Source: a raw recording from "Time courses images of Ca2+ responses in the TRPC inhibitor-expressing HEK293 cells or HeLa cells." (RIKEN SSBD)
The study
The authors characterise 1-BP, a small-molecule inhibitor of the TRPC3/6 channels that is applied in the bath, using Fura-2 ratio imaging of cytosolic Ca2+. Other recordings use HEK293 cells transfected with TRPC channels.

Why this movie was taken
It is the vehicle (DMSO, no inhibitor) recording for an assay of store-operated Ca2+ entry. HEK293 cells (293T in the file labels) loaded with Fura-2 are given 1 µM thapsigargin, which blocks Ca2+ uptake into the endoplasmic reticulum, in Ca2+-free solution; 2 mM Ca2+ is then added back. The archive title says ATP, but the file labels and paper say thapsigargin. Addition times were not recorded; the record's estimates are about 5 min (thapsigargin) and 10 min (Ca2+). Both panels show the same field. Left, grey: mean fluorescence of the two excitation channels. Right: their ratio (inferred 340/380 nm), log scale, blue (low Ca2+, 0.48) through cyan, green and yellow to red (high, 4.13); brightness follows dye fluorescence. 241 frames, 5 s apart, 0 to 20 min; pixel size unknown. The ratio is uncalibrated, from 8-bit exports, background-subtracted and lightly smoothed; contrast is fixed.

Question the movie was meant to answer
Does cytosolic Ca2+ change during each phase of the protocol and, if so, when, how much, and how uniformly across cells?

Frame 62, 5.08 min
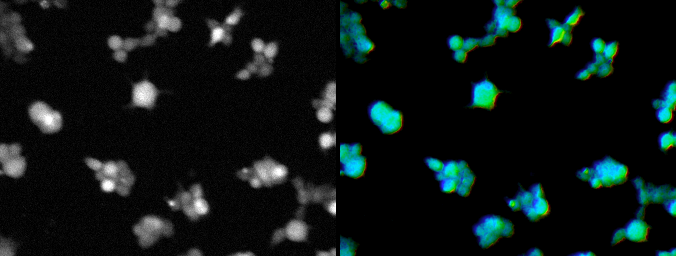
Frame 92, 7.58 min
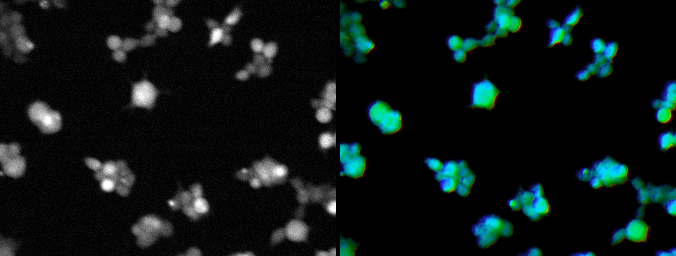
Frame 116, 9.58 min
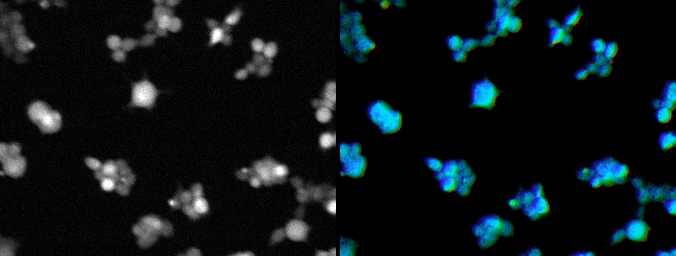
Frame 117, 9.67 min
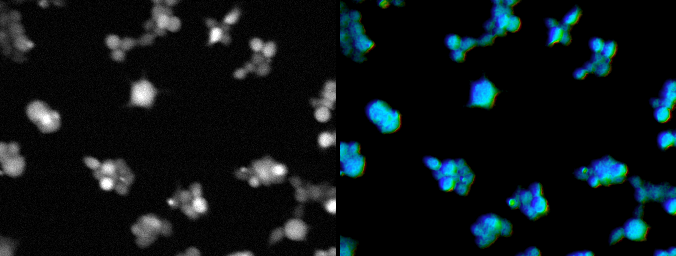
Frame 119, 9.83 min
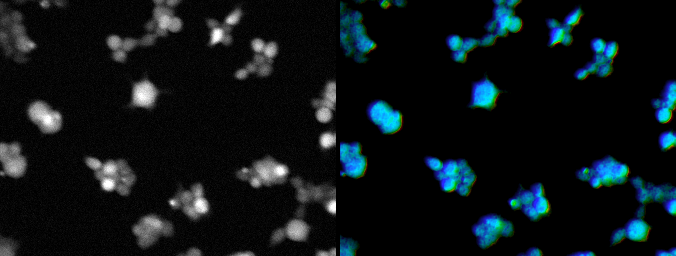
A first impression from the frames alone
Rounded cells release their stores but admit little Ca2+ on add-back, and fast export is a poor explanation. Seen: the upper right-edge round cell rises with its neighbours at 5.67-6.25 min (notes: to about 1.4) and is still clearly raised at 6.83 min, when the right-hand clump is fading. At 10.83 min it stays near its low pre-entry level while touching cells approach the scale limit. It reaches only about 1.1 near 13.3 min, then falls to about 0.8. The upper-chain cell behaves alike. In the close-up, a small round cell of the right-hand clump also lags its clump at 10.25-10.83 min and stays lower to the end. Inference: the slow decay of the release transient argues against strong extrusion hiding normal entry, so the defect probably lies in STIM1-Orai1 coupling, Orai1 amount or membrane potential. Store-operated entry is suppressed in M phase in other cells (cited in the notes), so rounding for division is one candidate. Poor adhesion or early death is another. If this is common, averaged traces mix two populations, which matters when 1-BP is compared with this control.

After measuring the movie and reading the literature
A few cells release calcium but barely refill
In one recording, 3 of 23 measured cell regions that clearly released stored calcium (one of them cut by the image edge) showed almost no rise when calcium was returned, while 19 others rose more than two-fold; the reason is untested.

What the claim most needs could not be run: Mn2+ quench for direct influx, a DNA or viability stain, and a second movie.

What is seen is narrow but clear. Thapsigargin empties the endoplasmic reticulum; returning Ca2+ then shows how well store-operated channels open. Of 30 hand-placed cell discs, 23 released at least 1.25-fold. On add-back 19 of these rose more than two-fold, one was intermediate, and three stayed below 1.25-fold. One of the three is cut by the image edge, so the secure count is two whole cells of 22.

The round cell at the right edge rises from 0.84 to 1.46 on release and returns to 0.85. After add-back it is still 0.91 when the cell touching it passes 3, then drifts to 1.13 at 13.25 min. The upper-chain cell behaves alike. Their steepest rises, 0.22 and 0.28 ratio/min, compare with 2.0-6.2 in 21 comparison discs.

Processing does not explain it. The ratio was decoded from colour of a background-subtracted, smoothed 8-bit export, so absolute values are rough. Shifted discs, background offsets, summed channels and a neighbour-glare test all leave the two cells flat at add-back. Averaging within discs could not create a split between touching cells, though it may blur small cells.

Three parts of the first reading failed. Round shape is not sufficient: two visually round cells entered 3.6- and 4.9-fold. The small right-clump cell, as I identify it, released little and entered moderately. The release decay, 1.42 min, is above the comparison IQR but within its range.

The inference that export is a poor explanation survives. Ordinary fitted export leaves first-minute influx of 0.07-0.11 against 2.25-4.34; hiding the weakest of those would need export near 86 per minute in one cell, and no positive value works in the other. Against this, the constant-export model fails later in some normal cells, and the estimated influx in the two weak cells is not constant.

The mechanism is untested. M-phase suppression is known in SiHa and U2OS cells (PMC4768259) and is the best single candidate at about 40%. Low Orai1, failed STIM1 coupling, depolarisation and poor adhesion remain. What is new is only this small split in one unsynchronised HEK293 field.

The source paper (PMC9266111) gives average time courses; passages read do not mention such cells. A minority this small would lower an average only modestly (inference).

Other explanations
- Fast export hiding normal entry (about 4%). Against: ordinary-to-slow release decay and the k needed. For: export may be activated by entry itself, and residual leak lowers the apparent k.
- Low Orai1/STIM1 or failed coupling outside mitosis (about 20%). Fits; untested.
- Poor adhesion, early injury or death (about 15%). For: round shape. Against: dye kept to the end (grey 185 > 168, 127 > 125), low Ca2+ and clear release. No viability dye.
- Depolarised membrane (about 10%). Fits; untested.
- Incomplete depletion or weak STIM1 activation (about 5%). Against: release x1.74 (U20) is large. For: ch7R's x1.38 is only ordinary, and store content was not measured.
- Artefact (about 3% for U20 and ch7R). *Clipping:* 0% of their grey pixels at the entry peak; E28 (51%) and c36 (13%) are clipped and not used. Clipping in the original channels cannot be inspected, but brighter n19 and c40 reach 2.6-4.0. *Dye:* answers the release. *Glare:* traces do not follow touching neighbours after add-back (correlation -0.24 and -0.09; bleed at most 2-4%). *Background, channel offset and drift:* tested, no effect on the verdict. Edge truncation leaves b45 less certain.

Percentages are judgement.

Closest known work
Nearest opened: PMC4768259 (passages). Single-cell [Ca2+]i measurement with thapsigargin-triggered store-operated entry; entry falls from S to M phase in SiHa and U2OS cells (nocodazole shake-off for M phase; traces are means of at least 100 cells). It cites M-phase inactivation by ER-plasma membrane uncoupling, Orai1 internalisation or STIM1 phosphorylation. Same: release/add-back logic, suppressed entry in a subpopulation. Differs: synchronised cells of other lines and known stage; here unsynchronised HEK293, stage unknown. Left as new: only that 2-3 of 23 release-competent discs in one unsynchronised HEK293 field show the split beside responding neighbours.

Others:
- PMC8616168 (passages opened): ORAI1 knockout strongly impairs add-back entry in HEK293; shows low Orai1 as an alternative, but in an engineered line.
- PMC7665045 (passages opened): cites reduced Orai entry in mitosis; its subject is NMDA receptors.
- PMC10805320 (keyword passages): thapsigargin entry assays in HEK293; no cell heterogeneity in those passages.
- PMC8158756 (reference list passage): cites Yu 2019 PNAS, contact-site remodelling but not STIM1 phosphorylation inhibiting Ca2+ influx in mitosis. That paper was not opened.
- PMC3552519 (Smyth 2009): known by citation; could not be opened.

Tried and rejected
- Clipping as the cause: rejected for U20 and ch7R, kept as a caution for E28 and c36.
- Channel misalignment and drift: disc shifts and summed-channel ratios leave the result unchanged.
- Background error and neighbour glare: tested, do not explain it.
- Repeated or spliced frames: none identical; consecutive jumps at most 0.5 px.
- Slow release decay as a distinguishing feature: rejected; slow side of the comparison range.
- Rounding as sufficient cause: contradicted by ch8 and n30.
- Automatic roundness score: failed, because touching cells spoil it.
- c31 as a further example: rejected.
- Constant small influx with constant export: only partly fits.
- Division of U20 or ch7R: none seen in the frames viewed; weak evidence.
- R23 and tip1, flagged by the scan: smaller but prompt entry; not counted.

